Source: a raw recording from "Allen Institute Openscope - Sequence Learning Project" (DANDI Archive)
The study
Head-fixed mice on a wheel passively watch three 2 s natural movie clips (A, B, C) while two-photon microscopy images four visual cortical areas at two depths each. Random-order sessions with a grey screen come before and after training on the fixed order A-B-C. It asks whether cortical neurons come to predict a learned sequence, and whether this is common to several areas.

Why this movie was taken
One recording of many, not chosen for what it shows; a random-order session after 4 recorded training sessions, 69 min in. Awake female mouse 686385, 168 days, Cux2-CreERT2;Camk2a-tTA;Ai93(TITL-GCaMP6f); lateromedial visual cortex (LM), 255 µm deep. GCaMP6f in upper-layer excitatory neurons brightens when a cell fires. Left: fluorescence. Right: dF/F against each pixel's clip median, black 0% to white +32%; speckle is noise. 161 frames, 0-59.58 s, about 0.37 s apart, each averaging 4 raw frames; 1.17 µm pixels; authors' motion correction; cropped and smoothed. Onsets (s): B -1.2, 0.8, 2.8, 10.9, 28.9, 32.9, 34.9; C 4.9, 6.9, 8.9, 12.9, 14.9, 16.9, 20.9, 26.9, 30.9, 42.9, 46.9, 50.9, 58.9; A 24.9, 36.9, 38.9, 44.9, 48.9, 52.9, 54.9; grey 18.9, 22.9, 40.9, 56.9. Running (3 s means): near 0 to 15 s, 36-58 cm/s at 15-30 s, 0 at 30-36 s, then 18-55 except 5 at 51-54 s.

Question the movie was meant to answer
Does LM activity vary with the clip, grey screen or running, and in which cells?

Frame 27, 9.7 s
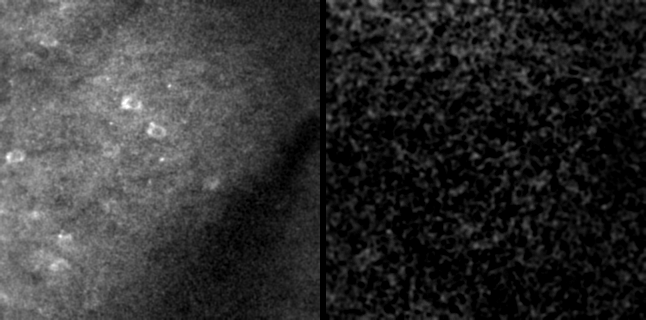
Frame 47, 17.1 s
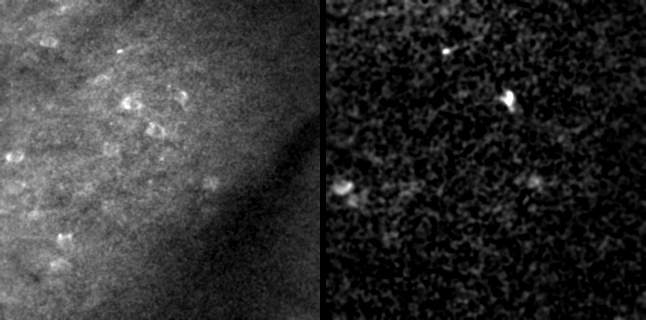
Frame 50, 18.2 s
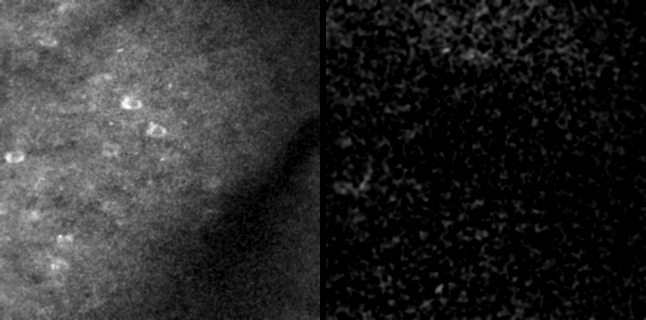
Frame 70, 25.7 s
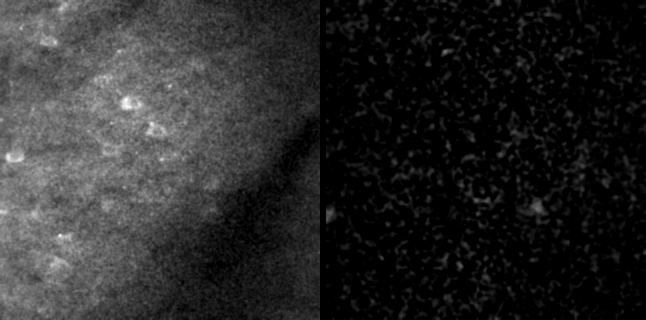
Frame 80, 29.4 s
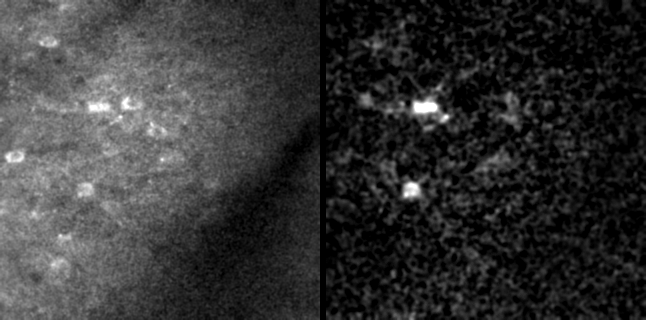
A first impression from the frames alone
Stimulus-change neuron whose strong bursts may be gated by running. Seen: strong bursts at 15.3, 17.1, 19.4, 27.2, 39.1, 41.3 and 47.3 s, each 0.2-0.6 s after a change to C, A or grey, including restarts of the same clip. None occurs after the roughly ten changes during clear stillness (0.8-12.9 and 30.9-34.9 s). The seven fall among about twenty changes at run onset or later, mostly during running. A small spot at its position at 3.4 s, 0.6 s into B, suggests the same timing at rest but far weaker. Known: locomotion raises visual gain in many mouse visual cortical cells. Inference: a temporal-contrast or surprise signal, indifferent to content, scaled by behavioural state. A rise at grey argues against simple contrast drive. The counts are small, and the first burst coincides with run onset.

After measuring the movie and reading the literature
Neuron fires at clip changes, mostly during running
In one minute of recording, all 11 bursts of a single mouse visual neuron came within about 0.6 s after one movie clip was replaced by the next picture, mostly while the mouse ran (9 of 14 such changes, against 2 of 10 at rest), and none came in the 4 cases where a clip followed a blank screen.

Neurons in visual cortex often fire briefly when a scene changes, and many respond more when the mouse runs. Does one LM neuron signal any change, as a surprise cell would, and only during running? One minute of one cell cannot settle this: full-session trials, pupil and clip pixels are missing.

The bursts are real. A soma with a short process brightens at every listed time, reaching 0.11-0.43 dF/F against noise of 0.017. Counting four weaker events, 11 of 11 fall within 0.6 s after a change, a locking that survives correction for the cells tested and changes of mask and neuropil weight. Motion, light and repeated frames do not explain it. Frame averaging blurs latency but cannot create a 2 s rhythm.

The state difference is present but thin. Out of a clip, the cell fired at 9 of 14 changes in running and 2 of 10 at rest (p = 0.047). Restricted to changes into B or C this is 5 of 5 against 2 of 10; none of 29 circular shifts matches the observed difference. C restarting after C gave 0.28 and 0.27 in running, 0.02 and 0.08 at rest. So rest weakens rather than abolishes the response. Against this, changes into C alone, ignoring predecessor, gave p = 0.10, and running came in few blocks.

The surprise reading fares worse. Clips replacing grey in running, a large change, drew 0 of 4 responses, after both strong and weak grey responses. By amplitude this differs from changes out of a clip (p = 0.018; p = 0.005 stratified by next clip), but by count it does not reach significance (p = 0.08), and the idea came after seeing the data. Into A only 1 of 5 changes counted, the end of B failed in its one running case, C>grey failed once, and responses declined over the minute. I favour, at about even odds, an offset or scene-cut response with running-raised gain; a specific local image step remains a strong rival. That running causes the gain is untested.

No other movie replicates it (0 of 5). The matching place in the same mouse a week earlier was nearly silent through about 30 changes at rest, which fits gating but may be another plane.

The record reports no such result and no paper on it was found. The nearest known work shows V1 cells answering sudden stops of passive gratings more strongly during running (PMC8655498). What is left as new is one LM cell, natural clips, and silence after grey in four cases. The deciding test is the full-session trace split by predecessor, next clip and speed.

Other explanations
1. Local luminance or feature step in the receptive field (last frames to first frames or to grey), with trial variability. About 0.3; overlaps with the best explanation. For: into C 4 of 4 and grey 3 of 4, but into A 1 of 5 (running, out of a clip). Against: A>A counted once (38.9 s) and failed once (54.9 s). Needs the clip pixels.

2. Content-indifferent surprise or temporal-contrast signal (first reader). About 0.1. For: same-clip restarts count, several contents. Against: 0 of 4 grey>clip changes in running, into A 1 of 5.

3. Stimulus-locked eye movement, blink or arousal transient. About 0.08. No pupil or eye data; most other cells are not locked.

4. State effect due to time or content instead of running. About 0.3 as a contributor to the state effect. Running comes in few blocks, and clearly still changes are only into B or C. Against: C>C matched, B/C-only counts and 0 of 29 circular shifts.

5. Artefact of acquisition or processing. Below 0.02. The projection is a single plane, so no projection effect. Averaging 4 raw frames (0.37 s) blurs latency, so exact onset cannot be resolved, but cannot create 2 s locking; clip-median dF/F and 3 s running means cannot either, though the running means make state uncertain at 36.9 and 50.9 s. The 60 s excerpt can produce misleading state and predecessor counts by chance.

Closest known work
Nearest: PMC8655498 (Muzzu & Saleem 2021, opened at passages). Mouse V1 neurons respond to sudden stops of drifting gratings not coupled to running, more strongly in running than stationary trials (174 neurons). Same: passive interruption of a stimulus with a running-enhanced transient. Differs: V1 electrophysiology, gratings. Left as new: one LM cell, natural clips, clip-to-clip and clip-to-grey changes, silence after grey in 4 cases.

PMC10632662 (opened at passages): open-loop running responses to flow perturbations exceed stationary ones; explained by feature selectivity plus locomotion gain.

PMC8967903 (opened at passages): six areas including LM; diverse running tuning, more apparent during stimuli. The passages read do not treat clip transitions.

PMC11289260 (opened at passages): V1 onset and offset dynamics differ with locomotion; this pattern is not described in the passages read.

PMC10849505 (opened at passages): V1 sequence learning, grey-responsive cells, omission responses; no running split in the passages read.

PMC11787536 (opened at passages): excitatory average does not respond to omitted images except at middle depth of LM; in a task, omissions rather than clip ends.

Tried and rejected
Motion, background light, duplicated frames and neuropil choice: rejected.

A field-wide transition response: rejected as main cause, since most active ROIs are not locked. A second cell at (276,110) is locked mainly to A (5 of 6 peaks, the other at A>grey), showing that the measure detects ordinary clip-locked cells. A process at (113,23) is locked over mixed changes, with no event after grey, but also has a peak at rest (7.4 s); (240,65) is partly similar. Leads only.

Same-clip v different-clip in running: no difference (4 v 14, p = 0.23).

Refractoriness after grey responses: unlikely, since silence also follows weak grey responses.

General rise of activity with running here: not significant (2.71 v 2.35 events per cell per minute, p = 0.25).

State effect restricted to all changes into C (7 v 6, predecessor ignored): p = 0.10, not significant. Response against speed within running: rho 0.42, p = 0.11.

The first seeded screen counted the same soma many times; redone with de-duplicated seeds.

